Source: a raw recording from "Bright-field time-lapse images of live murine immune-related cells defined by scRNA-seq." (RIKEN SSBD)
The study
The depositors filmed single live mouse cells, then isolated each with an automated cell picker and profiled it by single-cell RNA sequencing, which gave its type. One set covers three cell lines (T cell, leukemia, hematopoietic progenitor); the other covers primary blood CD4+ T, CD8+ T and B cells.

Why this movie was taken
It is one of many in a collection pairing live-cell images with sequencing-defined types, and was not chosen for any event. This cell was typed as the hematopoietic progenitor line; the three lines were apparently imaged as a mixture (inferred from the file name). No treatment, stimulus or control is recorded; medium, temperature and substrate are unknown. Single panel, greyscale transmitted light, 20x objective, Nikon Ti2-E, one focal plane. There is no fluorescent marker: brightness is optical contrast and depends on focus. 30 frames, 1 min apart, 0 to 29 min. The field is 32 x 32 µm, enlarged 4x from 100 x 100 px (0.08 µm per pixel as shown), with fixed contrast and no averaging. The crop appears re-centred on the cell in each frame, so travel across the dish cannot be read. Any other cell in view would be of unknown type.

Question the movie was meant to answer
No specific question is recorded; what do the outline, size and internal texture of this cell do over 29 min, if anything?

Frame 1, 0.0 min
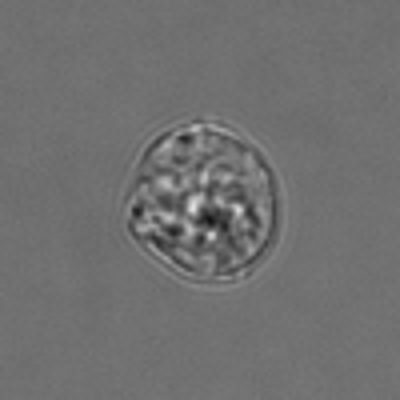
This is a single mouse hematopoietic progenitor cell from a line, identified by sequencing after filming. Progenitors of this kind grow in suspension, dividing while they stay uncommitted. In such blood cells a large nucleus usually fills much of the volume, surrounded by a thin cytoplasm with mitochondria and vesicles. Beneath the membrane, an actomyosin cortex pulls the surface towards a sphere, and local changes in cortical tension or actin assembly push out ruffles, blebs or a leading edge. With no stimulus recorded, the film probes only baseline behaviour: whether the cell holds its shape and volume, polarises, divides or deteriorates in 29 min.

At the start the cell is rounded, about 12 by 13 µm, with a continuous, sharp boundary that suggests an intact membrane. The cortex is not uniformly round: one side flattens and meets its neighbour at a blunt corner, which could be slight polarity, a retracting protrusion or weak attachment. The cell shows no bleb, long protrusion or cleavage furrow. Its interior is coarsely textured, densest near the centre and smoother along one margin, probably from organelles and nuclear structure overlapping in one focal plane. The nuclear edge cannot be traced with confidence, so cell-cycle stage remains open.

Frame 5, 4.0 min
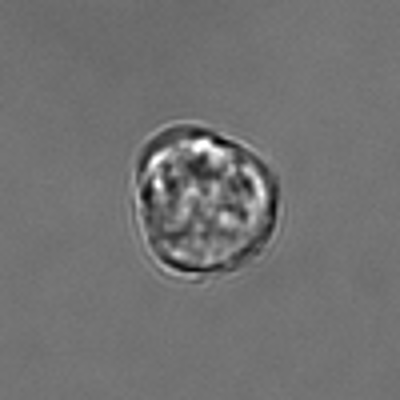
The progenitor's surface is restless, and its outline changes from one minute to the next. The blunt corner seen at the start softens, the cell becomes a broad oval (about 12.4 by 10.7 µm) at 2 min, then lengthens along the other axis with a new angle on a different side at 3 min. This argues against the first corner being a stable pole or fixed attachment.

By 4 min the cell is more compact, and a smooth crescent free of granules separates the textured interior from the membrane along one margin, ending at a shallow dent. This is probably a broad bleb, where pressure pushes membrane out past a weakened cortex, or an actin-rich lobe that excludes organelles. One frame cannot distinguish them or show whether it lasts.

Rolling of a loosely held, non-spherical cell could also explain much of this, since the internal texture reshuffles each minute. The slightly smaller outline therefore does not establish volume loss. The boundary stays continuous, and no furrow forms.

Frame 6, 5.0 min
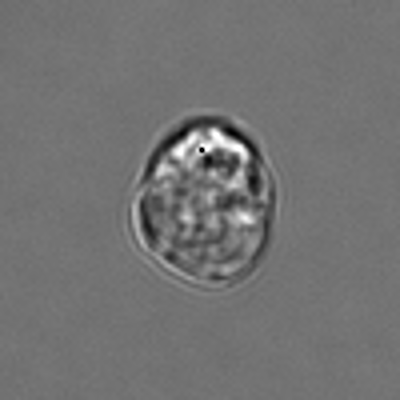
The progenitor lengthens within one minute, from nearly round to an egg shape about 13.5 by 11 µm, with a narrower domed end and a broader body. Shallow shoulders on both flanks mark where dome and body meet. Probably the cortex is tightening around the flanks or yielding at the dome, so cytoplasm shifts lengthwise. An asymmetric cell rolling into profile would look similar. The shoulders are too slight and uneven to count as a cleavage furrow.

The dome forms close to where the smooth crescent lay at 4 min, and a thin granule-free margin, about 1 µm thick, now runs around it. The crescent may therefore have spread along the swelling end rather than retracted, as a broad bleb would while its new cortex is still weak. In other cells bleb expansion takes about 10–30 seconds and retraction 1–2 minutes (PMC4632591), so one-minute frames cannot follow a single bleb. High-contrast material lines the margin from inside, perhaps crowded organelles, although thickness and focus could produce both it and the clear rim.

The cell's projected area is only about 5% larger than at 4 min, so the lengthening mainly reshapes the cell and neither minute supports a change in volume.

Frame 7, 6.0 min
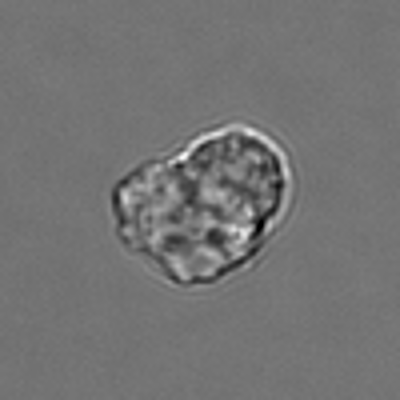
The progenitor is now deforming more strongly: within a minute the smooth egg becomes a lobed, angular body about 14 by 10 µm. A broad, smoothly rounded lobe forms one end, set off by a notch on one flank and a slight dent opposite, while the far end is crinkled with small corners. Probably cortical tension has become uneven, with a contracted band pushing cytoplasm into the lobe and the rest buckling or ruffling. The lobe is granular throughout, unlike the clear crescent at 4 min, so organelles have entered it if it is a protrusion.

Rolling of a rigid egg would not readily create the notch and corners, so real shape change is now favoured, although rotation may contribute. The indentations are shallow and unequal, arguing against cytokinesis, and one frame cannot show lasting front–rear polarity. The strong contrast lining the earlier dome has vanished, which favours thickness or focus over organelle crowding there. The boundary remains continuous.

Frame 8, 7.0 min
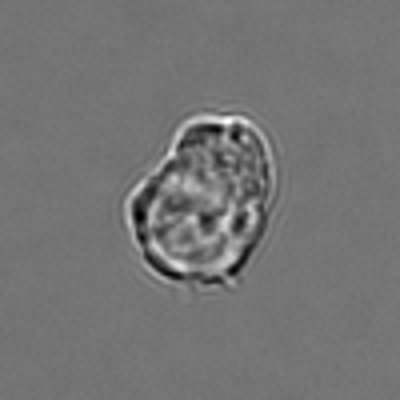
The progenitor keeps its two-part shape for a second minute: a granular lobe still sits beyond a notch on one flank, with only a slight dent opposite. Persistence through a turn of the long axis supports a real, locally contracted cortex rather than a momentary view of a rolling cell. The crinkled end has meanwhile rounded out, as if tension there has evened or cytoplasm has refilled it.

The body now shows a smooth-edged, rounded compartment about 7 µm across, coarsely patterned inside, probably the nucleus with clumped chromatin or nucleoli. The lobe is finely granular, so organelles probably crowd there while the nucleus stays in the body. This hints at polarity, but which end leads is unreadable without travel. A focus or orientation change could also have revealed this compartment.

Tiny spikes at the end opposite the lobe may be microvilli or retraction fibres. With one apparent nucleus and a one-sided notch, division remains unlikely.

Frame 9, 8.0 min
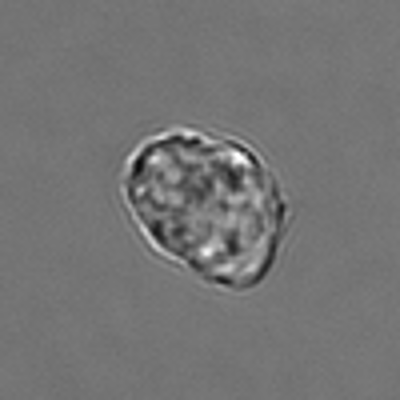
The progenitor loses its two-part shape within a minute and becomes a blunt, tapered oval about 14 by 11 µm, so the constriction seen at 6 and 7 min was short-lived or has turned out of view. Probably the locally contracted cortex relaxed and cytoplasm flowed back. The long axis now lies roughly across its former direction, so rotation may be mixed with deformation. Only shallow dents remain on the two long flanks, with no deepening furrow.

A smooth, granule-poor crescent now lines the narrower end, resembling the one at 4 min. Its return suggests that the cell repeatedly makes a thin, organelle-free margin, either a low bleb or an actin-rich lobe; a permanently clear region rolling back into view could look the same.

The rounded compartment is no longer traceable, and coarse texture fills most of the cell. Reorientation or focus could hide a nucleus, so this is no evidence of nuclear breakdown. The hint of polarity at 7 min is weakened.

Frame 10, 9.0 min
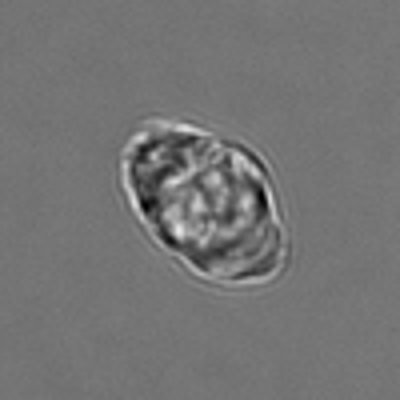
The progenitor stretches along its existing axis, from about 14 by 11 to 15.5 by 10.5 µm, and now looks organised end to end. Because the axis and both flank dents stay in place, real elongation is a better explanation here than rolling, perhaps through cortical squeezing along the flanks.

The granule-poor crescent persists at the same end for a second minute and has become a blunt cap behind a shoulder. Fine arcs now run across it, parallel to the membrane. In blebbing cells, old cortex can remain as an arc behind newly pushed-out membrane; folds in a ruffle or optical fringes from a focus shift are alternatives.

A rounded, coarsely patterned compartment about 7–8 µm across reappears centrally, probably the nucleus, with darker granular cytoplasm at the opposite end. This layout revives the suggestion of polarity and resembles a migrating leukocyte's clear front and organelle-rich rear, but direction of travel is unreadable. Division still has no support.

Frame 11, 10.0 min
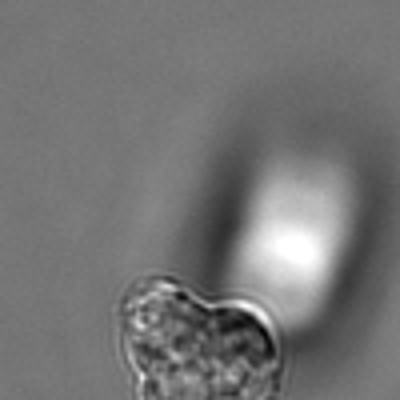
A second object, probably another cell of unknown type suspended outside the focal plane, has come beside the progenitor. It appears as a blurred, bright oblong, as a refractile body does when it focuses light out of plane. Overlap in projection does not show contact, so nothing here demonstrates adhesion or a response to a neighbour.

The sharply focused cell is probably still the progenitor, but the crop has shifted and cuts off its far side, so identity, full length and volume cannot be confirmed. Its visible end is about 13 µm wide and carries two broad granular lobes separated by a notch. If it is the same cell, the tapered oval has again become lobed within a minute, consistent with uneven cortical tension or two protrusions growing side by side; rotation could contribute. The strong edge contrast on the lobe nearest the blur may be partly optical.

The clear cap and central compartment are not recognisable, so lasting polarity is unsupported. Without the far side, the notch cannot be called a cleavage furrow.

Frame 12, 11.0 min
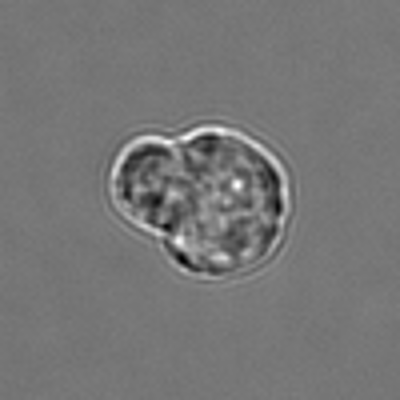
The progenitor is pinched into two unequal, connected parts: a granular lobe about 5–6 µm long and a rounder body about 9 by 12 µm, giving a cell about 14 µm long. Notches now face each other on both flanks, so a contracted cortical band probably encircles the cell and pushes organelle-rich cytoplasm into the lobe, as suggested at 6–7 min. The recurrence favours a cortex that repeatedly contracts and relaxes, although rotation could reveal a persistent waist.

Paired notches make early cytokinesis harder to dismiss than before. However, the parts are unequal, the neck is still about 7–8 µm wide, and no paired nuclei are visible; progressive narrowing would be needed to support division.

The out-of-focus neighbour is gone within a minute, consistent with a passing, unattached body. With the whole cell back in view, its size and texture fit the progenitor, although continuity across the displaced frame remains inferred. The outline is continuous, with no visible sign of rupture.

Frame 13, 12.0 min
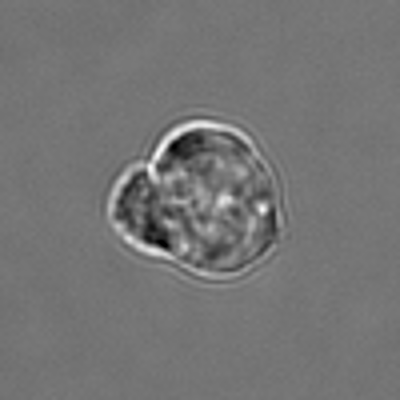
The progenitor keeps its two-part shape for a second minute, but the constriction becomes one-sided: one notch sharpens into an inward fold while the opposite one opens to a shallow dent. The neck stays about 7 µm wide, so it is not closing evenly as a cytokinetic ring would, and the case for division weakens.

The granular lobe shortens to about 4 µm while the body broadens to about 10.5 by 13 µm. Cytoplasm is probably draining back through the open neck, or the body is bulging beside the fold; a small rotation that tucks the lobe partly behind the body could also shorten it. The bright edge running inward at the fold fits such an overlap.

A rounded, coarsely patterned region about 8 µm across, probably the nucleus, occupies the body, with fine arcs and a smoother margin beyond it, as at 9 min. This supports an organelle-rich lobe outside a nucleus-containing body, though not a direction of travel.

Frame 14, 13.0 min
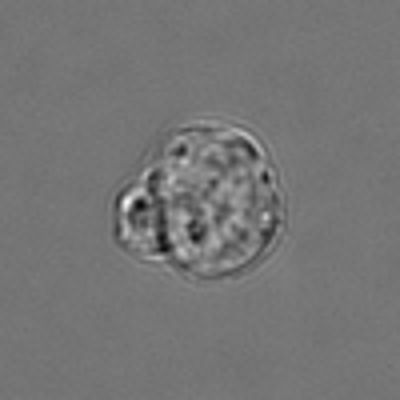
The progenitor keeps its two-part shape for a third minute, with the lobe on the same side of the body, so this episode outlasts the one at 6–7 min. The lobe is still about 4 µm long but has narrowed across its width from nearly 8 to about 6 µm. Its cortex is probably tightening and returning some cytoplasm to the body, which stays about 12–13 µm across.

The deep fold has given way to a stepped margin with a small bump, about 2 µm wide, between lobe and body. This could be a small bleb where membrane has yielded, or a fold opening out. A dark band now crosses the lobe's base, perhaps a cleft, overlapping membrane or packed organelles. The weaker rim contrast points to a focus shift, which could exaggerate these details and hide the nuclear region seen at 12 min.

The junction is somewhat narrower, about 5–6 µm, but the lobe has narrowed with it and no second nucleus is visible, so division remains poorly supported.

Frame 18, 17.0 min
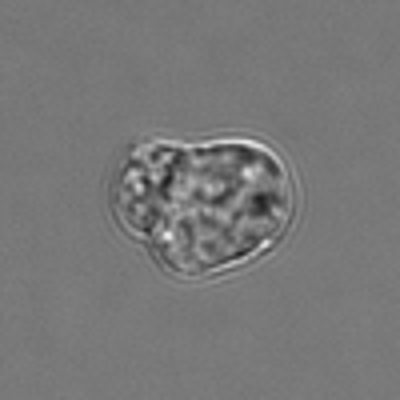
The progenitor maintains its granular lobe on the same side of a larger body through 17 min, six minutes since it first appeared in this episode, while the surface keeps remodelling. This favours a semi-stable polarised end over a passing bulge, and a freely tumbling cell would not be expected to hold one orientation so long. It may be an organelle-rich, uropod-like rear; cultured human CD34+ progenitors can form uropods (PMC2794375), but without travel or markers the identification here remains a guess.

At 14 min sharp notches isolate the lobe from a smooth, rounded body; by 15 min the body is angular and tapered opposite the lobe, then rounds again by 16 min. A bleb-like bulge nearly 3 µm wide appears beside the lobe at 16 min and is gone a minute later, consistent with membrane yielding and then being pulled back by rebuilt cortex, though rolling could hide it.

By 17 min the junction has widened to about 8 µm, which argues against cytokinesis. The lobe is broad again and about 4 µm long, so the narrowing I read at 13 min as cytoplasm returning to the body was not lasting resorption.

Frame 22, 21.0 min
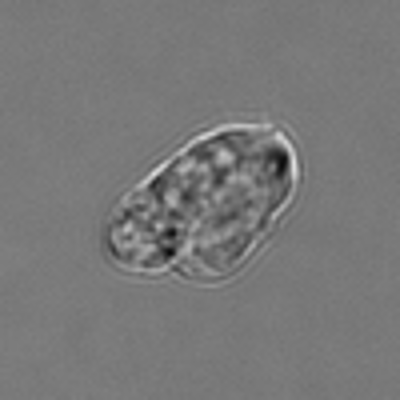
The progenitor tightens the waist around its granular lobe over two minutes, then stretches without opening it far. The neck narrows from about 7.5 to 5.5 µm between 18 and 20 min while the body rounds up and the lobe shrinks to about 4 µm long, probably as a contracting cortical band drives cytoplasm into the body. At 20 min a clear rim about 1 µm thick lines part of the body away from the lobe, perhaps a low bleb from raised pressure, though focus could exaggerate it.

By 21 min the cell has lengthened to about 17 by 10 µm, one flank is nearly straight, and only a single notch remains beside a smooth, granule-poor bulge. The cell is only 1–2 µm longer than over the previous three minutes and its projected area is almost unchanged, so either the flank cortex has relaxed and let the body extend, or a turn has hidden the opposite notch. Across the remaining notch the cell is still about 6.5 µm wide, so the waist has eased by only about 1 µm.

A dark line across the lobe's base at 20 min could mark a separating fragment or a late furrow. The neck does not close further, which favours continuous cytoplasm, but the easing is too small to settle it alone. The granular end persists, strengthening the case for lasting polarity.

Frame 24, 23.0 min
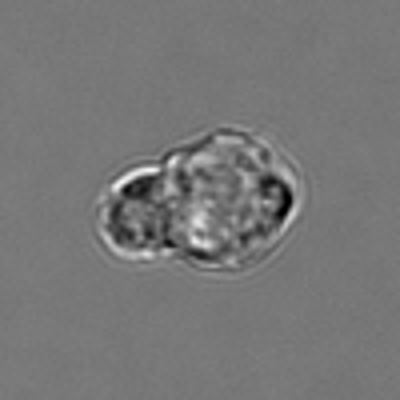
The progenitor keeps its waist at much the same width while the body behind it reshapes. By 22 min the elongated cell has become a rounded body about 10 µm across with a narrower granular lobe, and the neck measures about 6.5 µm, then about 7 µm at 23 min, close to its width at 21 min. The waist looks sharper mainly because a notch has returned on the flank that was straight. Probably a cortical band holds steady tension there while the rest of the cell rounds up; a small roll could also bring the second notch back into profile.

At 22 min the body shows one sharply bounded, coarsely patterned compartment about 8–9 µm across, the best candidate yet for a single nucleus lying wholly outside the lobe. With no matching nucleus in the lobe and a neck that is not narrowing, cytokinesis looks still less likely. The compartment's edge is lost by 23 min, more plausibly through reorientation or focus than nuclear breakdown.

A bump about 2 µm wide beside the lobe at 22 min is gone a minute later, while the body turns angular with small corners, consistent with blebbing or ruffling. The granular end persists, favouring lasting polarity.

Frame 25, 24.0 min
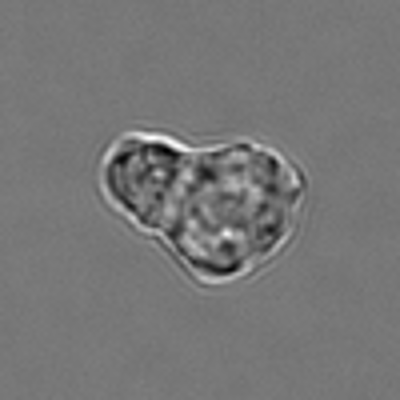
The progenitor keeps its granular lobe while its waist slackens rather than closes. The neck stays about 7 µm wide, but the sharp notch and stepped margin on one flank have smoothed into a broad, shallow concavity, leaving only a slight kink on the other. Probably the contracted cortical band is relaxing or spreading along the flank, with cytoplasm still continuous between lobe and body. The failure to narrow again argues against cytokinesis.

The cell is now bent, with the lobe angled relative to a heart-shaped body. Uneven tension on the two flanks could cause this, although rotation would also change the apparent angle.

At the end opposite the lobe, a small, granule-poor bump about 2 µm wide has appeared, probably a new bleb or small ruffle. Its position would suit a front facing a granular rear, but earlier bumps arose beside the lobe, so one instance does not identify a leading edge. The nuclear outline remains uncertain.

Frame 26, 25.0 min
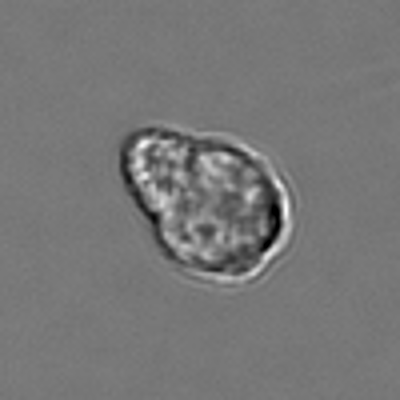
The progenitor straightens and rounds out within a minute, turning from a bent, heart-shaped cell into a compact pear about 15 by 10.5 µm. The broad concavity on one flank fills to a shallow kink, probably as cortical tension evens out and cytoplasm pushes the slackened flank outward. A small notch sharpens slightly on the opposite flank, so relaxation is uneven, but the neck remains about 7 µm wide and still gives no support for cytokinesis.

The granule-poor bump opposite the lobe is gone, leaving a smooth, domed margin. That fits a short-lived bleb or ruffle and weakens the idea that it was an established leading edge. The granular lobe persists, so the cell keeps its two-ended layout.

The lobe's rim has changed from bright to dark while the far end stays bright-edged, which suggests a tilt or focus shift; some of the straightening may therefore be rotation. A short dark line at the lobe's base could be a fold, and no nuclear outline is secure.

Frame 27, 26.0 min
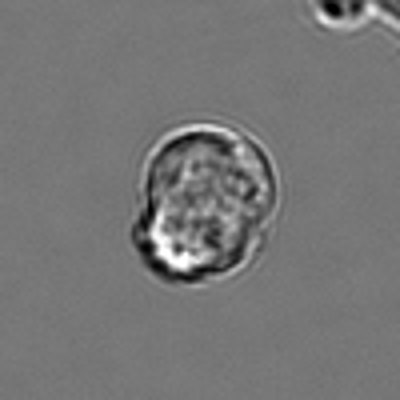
The progenitor becomes compact within a minute, going from a 15 µm pear to a rounded, two-part body about 12.5 by 10 µm. Probably its cortex has pulled the lobe in and cytoplasm has merged back into the body. However, the long axis has also swung round, so the cell may have rolled, tipping the lobe out of profile. The smaller outline is therefore no evidence of volume loss.

Indentations remain on both flanks, but the waist has opened to about 8.5 µm, again arguing against cytokinesis. The narrower end, perhaps the former lobe, is now broad and intensely refractile along one margin, as a thickened or tilted edge would be; without its distinctive granularity, lasting polarity is less certain. A bump about 2 µm wide beside the waist is probably a small bleb.

Part of another object, type unknown, enters view roughly 10 µm away without contact. The progenitor's continued identity is inferred from size and texture.

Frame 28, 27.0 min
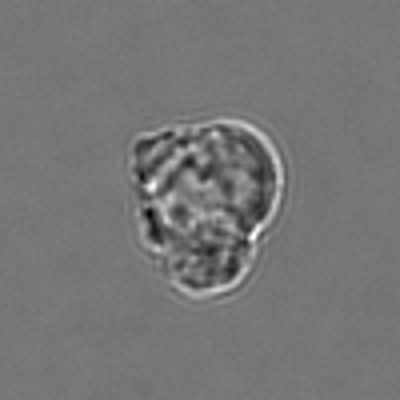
The progenitor shows a distinct granular lobe again within a minute, about 4 µm long beyond a neck of roughly 7 µm, but it does not point where the earlier lobe did. It lies about 120° round from its place at 25 min, close to the narrower end seen at 26 min. This favours the 26 min alternative that the cell rolled, carrying the lobe with it and briefly foreshortening it. Retraction of the old lobe and growth of a new one is also possible, so the recurrence supports a two-part cell more than a fixed polarity axis. The wide neck still gives no support for cytokinesis.

The body's surface has become strongly uneven. One flank remains a smooth dome ending at a sharp notch, while the other has formed a squared corner crossed by parallel ridges, with a separate low bulge nearer the lobe. The corner lies roughly where the lobe was at 25 min, so it could be a remnant of that lobe buckling as it is drawn in. The ridges may otherwise mark membrane ruffles, and the bulge may be a bleb or the enlarged 26 min bump. Rotation could have brought existing folds into profile. The boundary shows no obvious rupture, and no nuclear outline is secure. The neighbouring object has left view without visible contact.

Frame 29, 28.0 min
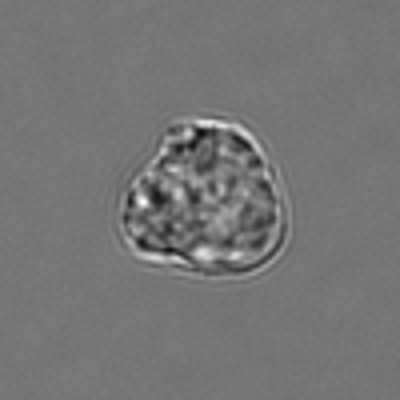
The progenitor loses its distinct lobe and waist within a minute and becomes a compact, rounded triangle about 12.5 by 12 µm. Probably tension has evened enough for cytoplasm to flow back into one mass, but the whole outline and texture have rearranged, so a roll that tips the lobe out of profile is equally plausible. The lobe reappeared after a similar disappearance at 26 min, so this is not evidence of lasting resorption or volume loss.

The squared, ridged corner is gone, which fits transient ruffling or buckling. A smooth, granule-poor rim, roughly 1 µm thick, now follows one broad margin and ends at a shallow fold, resembling the crescents at 4 and 8 min; it could be a low bleb or a thin actin-rich edge, although focus may exaggerate it. It lies where the granular lobe was, so either the cell has turned or its polarity is less fixed than I suggested.

A bump about 2 µm wide sits at the narrower end. No nuclear outline, deepening furrow or rupture is visible.

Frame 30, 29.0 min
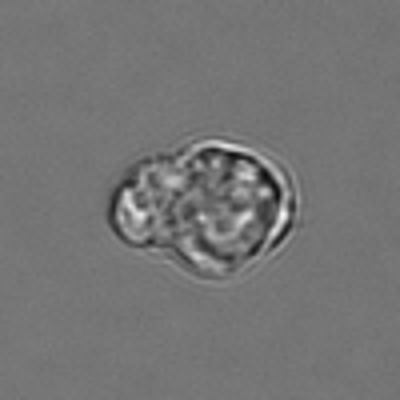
The progenitor is two-part again within a minute: a granular lobe nearly 5 µm long joins a rounder body across a neck of about 7 µm, and the cell is now about 15 by 11 µm. This supports reversible changes of the waist, with 28 min either a brief relaxation or a view with the lobe tipped out of profile. The lobe has swung about 80–90° from its 27 min position, back to the side it held from 11 to 25 min. A cell that rolled and rolled back, or one that re-forms its lobe at a favoured site, would both give this. Lasting polarity is therefore plausible but unproven.

On the body's flank, a smooth, granule-poor bulge lies outside a dark internal arc, probably a low bleb beyond older cortex, though a fold or focus could mimic it. No nuclear boundary is secure.

Over 29 min, the progenitor repeatedly changes shape and surface texture, probably through uneven cortical tension mixed with rolling. It shows no progressive furrow, sustained volume loss or visible rupture, so neither division nor death is supported.

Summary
This mouse hematopoietic progenitor keeps remodelling its surface without a recorded stimulus. The likely mechanism, based on other blood cells, is an actomyosin cortex whose uneven tension pinches the cell and moves cytoplasm, while weak spots bleb or ruffle. No cortical protein is labelled here. The cell starts rounded with a blunt corner (0 min), becomes egg-shaped (5 min), forms a notched lobe (6–7 min), loses it (8 min) and elongates with a clear cap (9 min). A waist with paired notches appears at 11 min, and a granular lobe stays on the same side through 25 min. The neck narrows from about 7.5 to 5.5 µm between 18 and 20 min, then eases to 6.5–7 µm from 21 to 25 min without closing. The lobe is indistinct at 26 min, points elsewhere at 27 min, is lost at 28 min and is back on its former side at 29 min. Rolling and focus shifts contribute to the changes.

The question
The movie answers it partly. The outline clearly changes: rounded at 0 min, tapered at 8 min, and two-part at 13, 24 and 29 min. Size shows no lasting trend; projected area stays between about 120 and 143 µm², slightly larger while the cell is lobed, and length varies from about 12 to 17 µm, with width often falling as length rises. One focal plane cannot measure volume. Internal texture rearranges every minute, and no turn within the image plane restores it, so internal movement, out-of-plane rolling or focus must be involved. A single probable nucleus is best seen at 22 min. The neck never falls below about 5.5 µm and does not narrow progressively, which argues against cytokinesis, and no rupture is visible. Three other cells of this line in the collection stay much rounder, with brief bumps but no comparable lasting lobe in the frames examined, so this behaviour is not universal in the line. Identity across the displaced 10 and 26 min frames is inferred, and travel is unreadable.

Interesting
1. The waist narrows by about 2 µm and partly recovers (18–24 min), which could mean a myosin-driven cortical band that contracts reversibly. I am moderately sure the waist is real, but less sure of its width changes, which a small roll could mimic, and unsure of the mechanism. Labelled myosin and actin in three-dimensional imaging, with and without blebbistatin under non-phototoxic illumination, would test it.

2. A granular lobe keeps to one side from 11 to 25 min and returns there at 29 min, while the probable nucleus, where visible, lies in the body. This could be a uropod-like, organelle-rich rear; cultured human CD34+ progenitors form uropods (PMC2794375). Confidence is low to moderate, since the lobe points about 120° away at 27 min, vanishes at 28 min, and direction of travel is unknown. Uncropped tracking with mitochondrial, nuclear and ERM markers would show whether the lobe trails.

3. Smooth, granule-poor margins (4–5, 8–9, 28 min) and brief bumps (16, 22, 24 min) suggest blebs or actin-rich ruffles. The bumps' loss within a minute fits blebs, which in other cells expand in 10–30 seconds and retract in 1–2 minutes (PMC4632591). Confidence is low to moderate, because focus can mimic clear margins. Imaging membrane and actin every few seconds would distinguish initially actin-poor blebs from ruffles; repeating it at lower light would test whether imaging stress causes them.

